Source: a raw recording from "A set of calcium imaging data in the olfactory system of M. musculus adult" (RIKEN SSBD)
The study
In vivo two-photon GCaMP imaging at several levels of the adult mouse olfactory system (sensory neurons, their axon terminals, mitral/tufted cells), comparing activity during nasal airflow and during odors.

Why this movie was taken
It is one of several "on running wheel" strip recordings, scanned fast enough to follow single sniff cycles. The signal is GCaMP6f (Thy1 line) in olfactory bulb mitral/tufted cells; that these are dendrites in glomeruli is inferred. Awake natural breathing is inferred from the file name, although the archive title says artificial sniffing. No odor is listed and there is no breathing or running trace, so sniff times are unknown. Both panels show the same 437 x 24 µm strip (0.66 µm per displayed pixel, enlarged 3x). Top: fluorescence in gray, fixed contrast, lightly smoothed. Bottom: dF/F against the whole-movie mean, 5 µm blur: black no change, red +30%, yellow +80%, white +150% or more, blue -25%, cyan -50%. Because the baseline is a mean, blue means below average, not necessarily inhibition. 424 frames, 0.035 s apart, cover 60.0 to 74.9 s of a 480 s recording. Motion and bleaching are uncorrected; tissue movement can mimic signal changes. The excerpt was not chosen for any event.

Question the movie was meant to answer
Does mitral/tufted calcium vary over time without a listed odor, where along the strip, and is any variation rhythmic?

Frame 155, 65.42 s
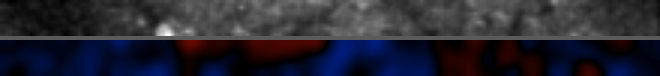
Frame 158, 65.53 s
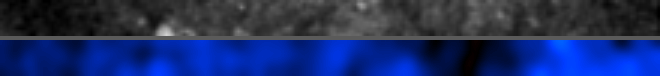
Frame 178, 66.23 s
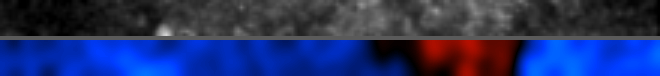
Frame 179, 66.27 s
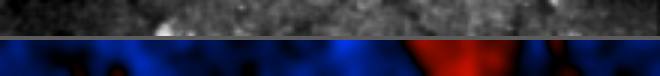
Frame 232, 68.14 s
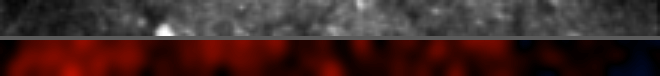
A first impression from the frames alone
A fast pulse near 5.7 Hz occupies some glomerulus-like territories and skips the one between them. Seen: outer mitral/tufted dendrites pulse in trains about 0.15 to 0.2 s apart (63.73-64.40 s and 72.65-73.95 s). The earlier analysis in the notes finds a spectral peak near 5.7 Hz there and in the stretch beside the compact profile, but none in the second patch, where an added 2% oscillation would have been detected. Known: receptor neurons can be airflow sensitive, and output neurons can follow sniffs without odor. Inference: sniff-locked input reaches only some receptor types, or local inhibition cancels it in the second patch. A whole-field movement should not skip a central territory. Stepping frequency overlaps this band. Direct heartbeat is less likely because awake mouse heart rate is usually about twice as fast.

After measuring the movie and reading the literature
Breathing-rate pulses differ in strength between glomeruli
In an awake mouse given no listed odor, mitral/tufted calcium pulses about 5.7 times a second, probably with each sniff; the pulse is strong in some glomerulus-like patches, and in one patch it is no larger than in the dark gaps beside it, so that patch may lack a pulse of its own.

No sniff trace, second color or depth signal exists here, so cause is inferred, and the key control for the 'skipped' patch came out undecided. Dark gaps beside it pulse as much as it does.

What is seen is a fast rhythm in mitral/tufted fluorescence that differs in strength between glomerulus-like territories. Near 5.7 Hz the peak over background is 8.3x in the outer stretch, 5.8x beside the compact profile and 5.2x in the middle; the second patch has only a 2.3x bump at 6.1 Hz. The outer stretch gives 77 pulses, median interval 0.176 s, and both trains the reader named are there. The rhythm is in 4 of 4 running-wheel movies, and in 17 of 19 territories its absolute size exceeds every dark gap measured in the same strip.

Does it skip the second patch? A pulse locked to the outer stretch is measurable there: 3.7% peak to peak, above all shifted nulls, coherent after motion removal, though not in the last third of the movie. But in absolute fluorescence it is 0.043, between the flanking gaps at 0.034 and 0.051, with phase also between theirs. Background light can account for it. So the reader may be right that the patch has no pulse of its own; the pixels cannot separate that from a weak pulse. In relative gain it is not clearly different from the middle patch either. No other movie had a patch at gap level, so a skip is at best 1 of 4 movies.

Sniffing is the likeliest clock. The rate fits awake breathing, and brightness in the pulsing patches falls when pulses are sparse. The outer stretch leads by 44 degrees, with steps at borders rather than a scan ramp. Against this, displacement shares the rhythm and 5 of 7 gaps in the other movies stay coherent after motion removal, so coherence alone proves little. In-plane shifts are too small to make the pulse; axial motion and stepping are untested.

The second patch brightens when pulses are sparse (r=0.37), but this weakens after correction (p about 0.065) and a related test failed.

The nearest opened paper, PMC7378796, reports sniff-locking without odor, in 64.6% or 90.3% of awake sensory-terminal glomeruli by test. PMC3610170 reports it in mitral/tufted populations. What remains new is one possibly uncoupled patch in 15 s. The probable source, Iwata et al. 2017, could not be read. I score it low.

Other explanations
1. Tissue motion as main cause, about 8%. For: whole-field displacement explains 41% of outer band variance (null 95% 19%), displacement measured in the second patch alone 30% (null 23%); gaps also carry the rhythm. Against: rigid shift predicts at most 0.74% outer change per SD against 5.5% band rms; after motion removal beside-outer coherence is 0.90 (null 0.42); edges and phase follow territories. Axial motion is untested, so the reader's 'movement should not skip a territory' is too strong.
2. Background light or neuropil spreading the rhythm: certainly contributes, since gaps are coherent; it explains the second patch, not the 17 territories above gap level.
3. Stepping as the clock, about 5%: untested.
4. Heartbeat, about 2%: rate low for an awake mouse (established knowledge), intervals 0.14 to over 0.28 s.
5. Active cancellation by local inhibition in the second patch, about 10%: opposite slow behavior is compatible but weak after correction.
6. Spectral masking as the only reason for the missing peak: I favored this at first; after the gap test about 35%.

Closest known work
Nearest opened: PMC7378796. Same: GCaMP6f, sniff-locking without odor, differing between glomeruli in phase and in whether it reaches significance; awake OSN glomeruli locked 64.6% by inhalation-triggered average, 90.3% by warped alignment. Differs: its awake glomerular imaging is of OSN terminals, with measured sniffs. Left as new: only that one M/T patch of 19 territories, lying between pulsing neighbors, pulses no more than its flanking gaps.
PMC3610170 (opened): awake M/T GCaMP2 follows sniffs without odor; a schematic caption says each sniff gives a small response in all glomeruli. Differs: slower indicator, no patch-by-patch rhythm at this rate seen in the passages read.
PMC8059884 (opened): glomerulus-specific inhalation-linked glutamate input to M/T dendrites, mostly with odor.
PMC6597857 (not opened, abstract): inhalation-linked dynamics across bulb cell types with artificial inhalation of odorant.
Iwata et al. 2017: not available.

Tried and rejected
Repeated frames: none. Scan-time ramp: rejected. In-plane motion as sole cause: rejected by size and by removal; estimator checked with injected shifts, slope 1.18. Second patch as a mixture of neighbor signals: 60% of band power left, inconclusive. My own first conclusion, that the locked pulse disproves the skip: withdrawn, as gaps show the same absolute pulse. Processing: display smoothing and 8-bit gray with gamma (undone) could spread signal a few micrometers but not create a rhythm; averaging over each territory was mine; dF/F against the mean without offset subtraction distorts relative gain in dim regions, hence absolute values; the territories were drawn by hand. A 15 s excerpt cannot show persistence. Not testable: full 480 s, sniff, paw, second fluorophore.

